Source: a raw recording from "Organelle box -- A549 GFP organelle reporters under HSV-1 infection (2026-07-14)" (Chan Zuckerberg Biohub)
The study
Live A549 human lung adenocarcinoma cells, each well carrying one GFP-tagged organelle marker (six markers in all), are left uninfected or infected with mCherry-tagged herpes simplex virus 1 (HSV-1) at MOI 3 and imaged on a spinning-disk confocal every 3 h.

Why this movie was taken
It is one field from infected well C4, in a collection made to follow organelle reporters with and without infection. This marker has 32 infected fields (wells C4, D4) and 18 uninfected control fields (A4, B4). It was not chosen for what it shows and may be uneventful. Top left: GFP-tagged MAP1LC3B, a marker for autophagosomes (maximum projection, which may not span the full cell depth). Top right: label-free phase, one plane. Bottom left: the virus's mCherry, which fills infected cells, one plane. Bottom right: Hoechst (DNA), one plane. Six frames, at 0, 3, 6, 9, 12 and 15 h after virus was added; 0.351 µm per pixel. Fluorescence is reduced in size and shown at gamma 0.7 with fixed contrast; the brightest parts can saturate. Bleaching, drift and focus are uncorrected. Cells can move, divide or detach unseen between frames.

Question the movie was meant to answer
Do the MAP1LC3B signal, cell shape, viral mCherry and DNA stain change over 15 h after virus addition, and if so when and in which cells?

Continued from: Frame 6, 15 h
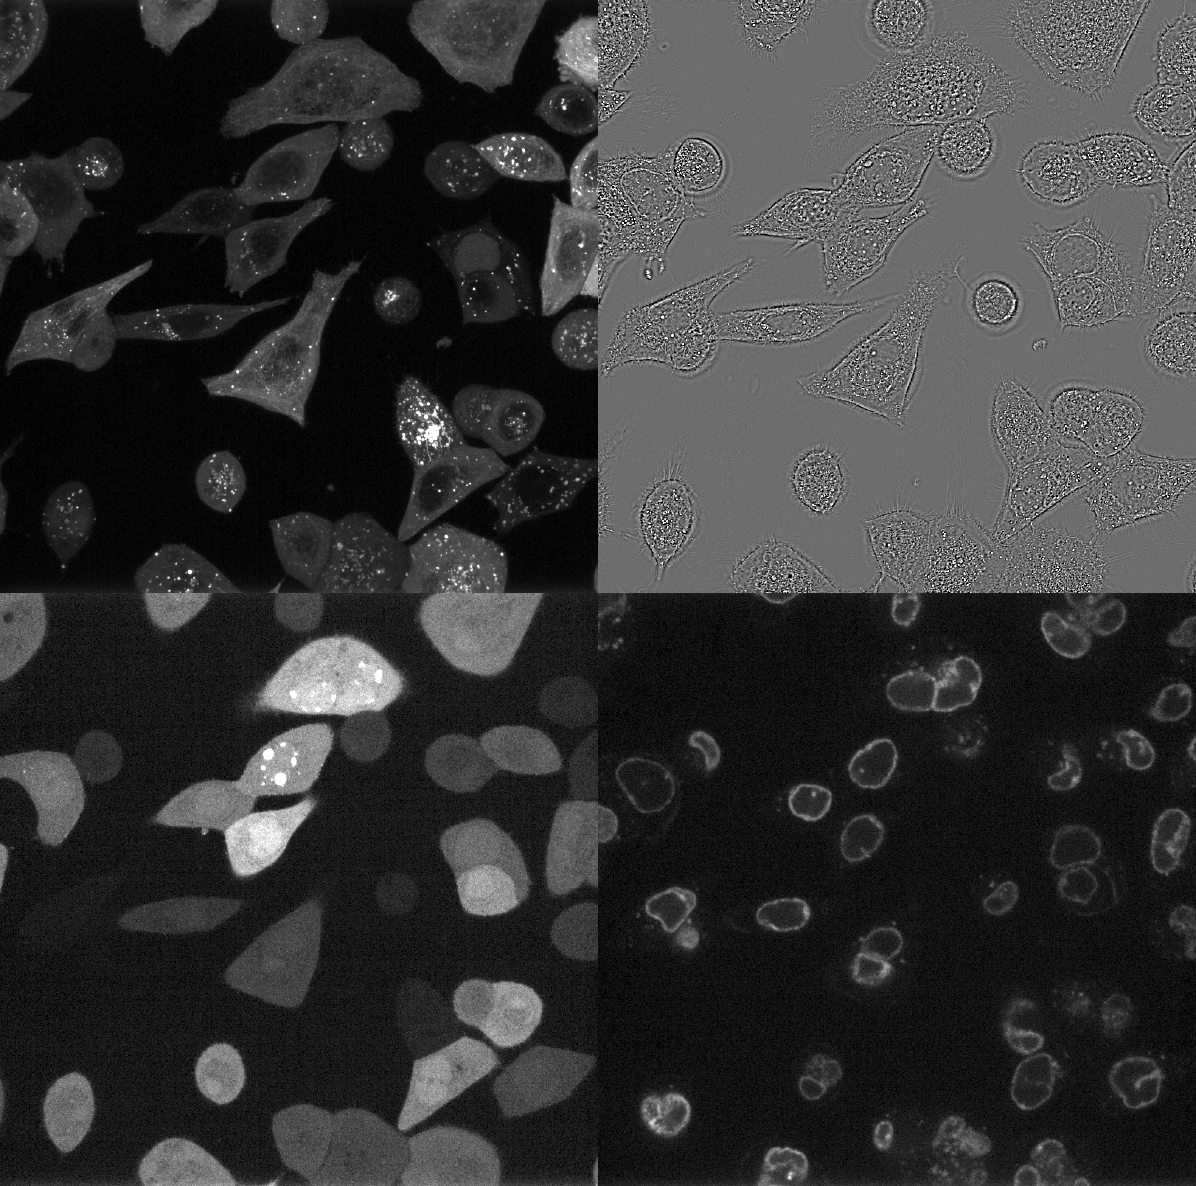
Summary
These A549 cells passed from basal autophagy into staggered HSV-1 expression. LC3B moves from cytosol onto forming autophagosomes, so puncta reflect the balance between their formation and clearance. At 0 h, puncta were already uneven between neighbours and mCherry was at background. At 3 h, one cell was probably entering productive infection, with barely detectable mCherry and a nucleus hollow in Hoechst. By 6 h, several cells expressed mCherry, many cells had contracted or rounded, opening the layer, and LC3B puncta had become larger and brighter, often before visible mCherry. At 9 h, puncta per cell area peaked, hollow, rim-stained nuclei were widespread, consistent with viral replication compartments displacing host chromatin, and bright mCherry foci stood in the nuclei of two cells. By 12 h, most cells were positive and many fine foci had given way to fewer, larger ones. By 15 h, nearly every cell was at least faintly positive, and one cell's LC3B had shifted into its nucleus. Puncta fell in several cells as mCherry rose but persisted in others. Some rounded cells re-spread, and most cells remained attached.

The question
Largely answered for timing, partly for cause. mCherry clearly changes: trace at 3 h in the upper-middle cell, several cells at 6 h, most by 12 h, brighter still at 15 h. Hoechst shifts from filled nuclei (0 h) to peripheral rims, isolated at 3 h and widespread by 9 h, though sharper focus contributes. Cells contract and round from 3 h, mainly by 6-9 h, often before visible mCherry; cover falls from about 73% to 42% of the field by 9 h. LC3B puncta per cell area rise about threefold by 9 h, then ease; strongly mCherry-positive cells carry roughly half as much as other cells or less at 9-12 h, with clear losses in the upper-middle cell by 9 h and in late responders at 12-15 h. In two uninfected fields, cells spread and some divided, nuclei stayed filled, mCherry stayed at background and puncta fell to about half or less by 9 h. Two other infected fields repeat the contraction and puncta rise. These changes therefore go with infection, but the uninfected wells do not say which viral step causes them. Without a flux measurement, formation and clearance cannot be separated.

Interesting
First, nuclei often look hollow while mCherry is still faint, at 3 h and especially at 9 h, whereas very few do so in the uninfected fields. Chromatin displacement may mark infection before the reporter does. I am moderately confident; Hoechst z-stacks with staining for the viral replication protein ICP8 would test it.

Second, mCherry foci enlarge in few nuclei, and in the upper-middle cell the nucleus that hollowed first gains clear foci only by 15 h. Viral condensates may merge, with each nucleus progressing separately. The change in foci is clear; merging and shared cytoplasm are inferred. Minutes-scale imaging, a membrane marker and photobleaching recovery would help.

Third, in the upper cell of the right-hand touching pair, LC3B reverses between 12 and 15 h: its nucleus becomes about four times brighter and its cytosol less than half as bright. The bright area matches the Hoechst outline and the cell keeps its mCherry, so the reversal is clear and overlap or plasma-membrane rupture is unlikely. Whether LC3B is imported, trapped or lost from the cytosol is unknown, and it is one cell. Confocal z-stacks with a lamin marker and a non-lipidatable LC3B mutant would distinguish these.

